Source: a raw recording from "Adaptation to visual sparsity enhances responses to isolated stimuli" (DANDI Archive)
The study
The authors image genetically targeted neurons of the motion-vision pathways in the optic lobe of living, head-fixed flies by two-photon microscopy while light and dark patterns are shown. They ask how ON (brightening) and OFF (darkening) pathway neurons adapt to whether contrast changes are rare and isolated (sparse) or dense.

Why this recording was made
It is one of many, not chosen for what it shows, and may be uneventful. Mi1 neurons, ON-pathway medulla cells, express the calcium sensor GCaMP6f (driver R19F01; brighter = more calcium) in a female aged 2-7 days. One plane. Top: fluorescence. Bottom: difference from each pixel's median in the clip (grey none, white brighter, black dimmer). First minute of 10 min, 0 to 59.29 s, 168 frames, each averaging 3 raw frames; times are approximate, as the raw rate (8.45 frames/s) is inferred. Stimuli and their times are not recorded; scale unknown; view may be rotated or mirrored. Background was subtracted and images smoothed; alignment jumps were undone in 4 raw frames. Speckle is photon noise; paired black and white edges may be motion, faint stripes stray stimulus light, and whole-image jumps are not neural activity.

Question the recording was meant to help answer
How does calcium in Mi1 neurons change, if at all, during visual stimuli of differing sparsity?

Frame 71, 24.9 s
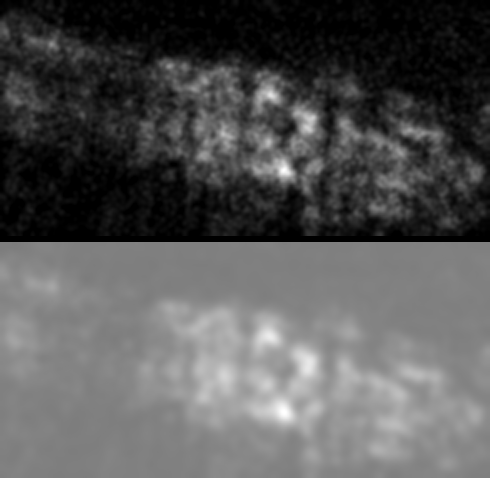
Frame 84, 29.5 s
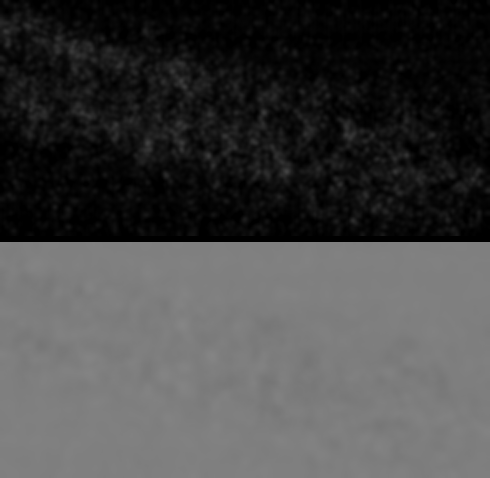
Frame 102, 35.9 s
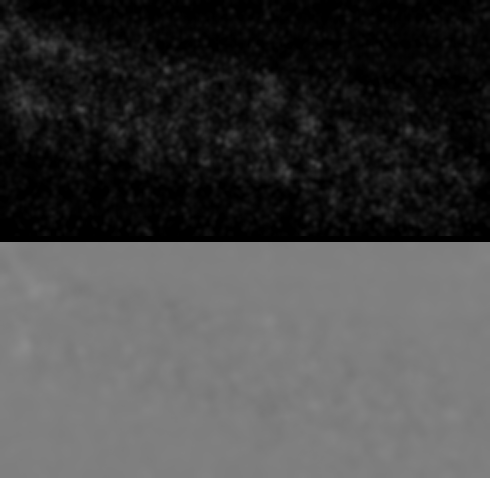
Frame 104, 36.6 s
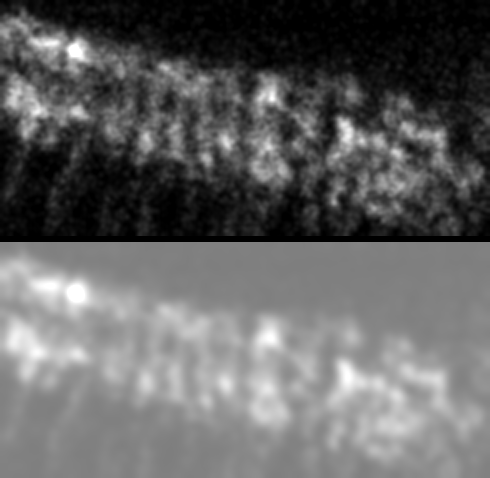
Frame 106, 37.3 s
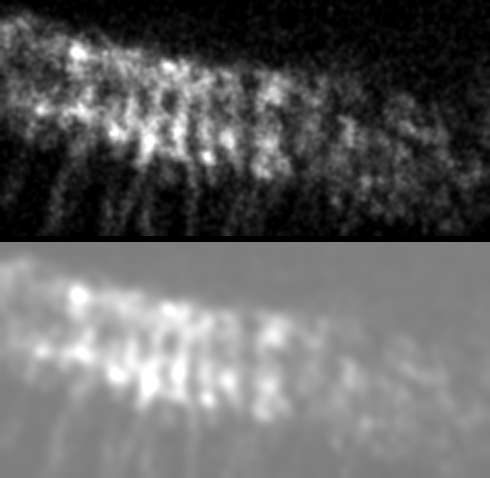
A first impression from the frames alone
Activity seems to stop at the same few column boundaries in separate responses, suggesting fixed blocks rather than smooth travel. Seen: at 24.9-25.2 s strong calcium ends abruptly at a point in the trace half, and at 45.4 s a brightness step lies at about the same column position although that sweep ran the other way. At 32.0 s the local activity ends sharply at the inner edge of the mesh, where a dim gap also appears at 36.9 s. At 56.8 s the remaining activity is a block with two steep sides. By eye the boundaries look roughly evenly spaced. Inference: the stimulus may be bars or patches on a fixed grid that switch in turn, so the apparent waves would be stepped in-place responses. This would change how the earlier notes read direction and speed. Fixed differences in labelling or a gap in the cut plane could also place boundaries.

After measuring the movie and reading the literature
Fixed column borders, but activity still sweeps across
In one fly's visual brain, four of four strong responses changed their time course at the same two places along the row of columns, yet the main wave of activity kept travelling between those places in all four, so fixed blocks switching in turn do not explain it.

The cause could not be tested: the record has no stimulus log or eye map, and the source paper was not found. What follows is what the pixels show.

Mi1 cells repeat once per medulla column, so a slice along the array is a strip of the fly's map of visual space. The reader saw responses stop at the same places and suspected fixed blocks instead of travel.

Two places recur. Comparing neighbouring time courses, a measure blind to brightness, I found borders at x=282 and x=328 in 4 of 4 strong responses, never both matched in 20,000 shifts. They persist in the upper half of the band (4 of 4) and mostly in the lower half (3 to 4 of 4) at 6 and 10 px separation, but weaken at 16 px. The reader's border near 150 is weak, at most 2 of 4. Even spacing is not supported (p=0.63).

The columns between 282 and 328 are sometimes out of step. They lie outside both flanks in 11 of 40 active frames, brighter in 4 and dimmer in 7; at 46.5 s they are dark between bright neighbours and at 54.7 s the reverse. A gain difference cannot reverse sign, although the seam at 328 is partly dim labelling. Similar groups exist in 2 of 2 flies with the same response sequence, so this is not a peculiarity of one animal.

Blocks instead of travel is not supported. Peak time moves linearly across the array in 4 of 4 sweeps (R2 0.91-0.98). With borders taken only from other events, timing still advances inside blocks in 4 of 4, and in 0 of 4 do the borders improve a line more than random ones. Against this, pure steps beat random steps in 2 of 4; half-fall time was poorly linear in 1 of 4 sweeps; the 24 s onset is stepped; and only 3 of 6 responses in the other flies were clearly linear. Frame averaging and smoothing blur fine steps, and single cells must respond in steps, so only blocks wider than about 45 px are argued against.

The ordinary account is best, at about 60%: a retinotopic array, cut so that some columns see displaced points, answering moving and perhaps patterned stimuli. Column groups sharing circuit state remain possible (6%). The nearest paper opened describes Mi1 receptive fields pooled over cells; what is left is a description of break positions in one array and a practical caution to treat x=282-328 separately.

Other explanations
(a) Fixed-grid bars or patches, all waves being in-place switching: about 10% as the whole account. For: 24 s stepped onsets; step-only fits in 2 of 4 sweeps. Against: slope remains inside held-out blocks in 4 of 4, and borders add nothing beyond random ones in 0 of 4. Patterned stimuli as one part of the sequence remain likely (perhaps 40%, compatible with the favoured account).
(b) Labelling differences or a gap in the slice: about 15% as the whole account, and certainly contributing at 328. Against: the group at 288-322 is above both flanks in 4 frames and below both in 7.
(c) Different cell or circuit properties, or local network state: about 10%. For: the group differs repeatedly. Against: its overall trace still correlates 0.89-0.92 with neighbours; no stimulus-independent evidence.
(d) Motion, scan, averaging or projection: about 5%. Borders are seen in upper and lower halves of the band; a raw frame lasts only about 0.12 s. But three-frame averaging, smoothing and averaging across depth blur fine steps and could make them look smoother, which limits the smooth-travel claim, not the borders.

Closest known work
Nearest: PMC13211874, opened at passages: same cell and GCaMP6f; Mi1 flash responses and receptive fields from noise bars, pooled over cells. Differs: no position-time map of neighbouring columns in the passages read. What is left is only a description of where responses break along one array. PMC10882054, opened at passages: variable responses and wiring among Tm9 columns, without apparent spatial order; different cell. PMC8371135, opened at passages: Tm9/Tm4 receptive fields with 5-degree bars; different cells. PMC6823504, opened at passages: Mi1 voltage and glutamate with full-field stimuli; no spatial blocks.

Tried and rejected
Percentile-normalised kymographs as proof (shared gain patterns create edges): replaced by gain-independent correlation. Half-maximum onset: jumps between peaks in double-peaked events. Half-fall time: unreliable in the 44 s event (R2 0.64), so peak time was added. First lower-half border test returned all zeros because of one blank column; repeated with it dropped. The first step-versus-line test used borders from the same events, hence circular; repeated with held-out borders. The weak 32 s event is too noisy for the border measure. Even spacing: tested, not supported. My first claim that the 3 sweeps settle smooth travel was too strong. Uniqueness of the out-of-step group: rejected, since it occurs in both matched flies.

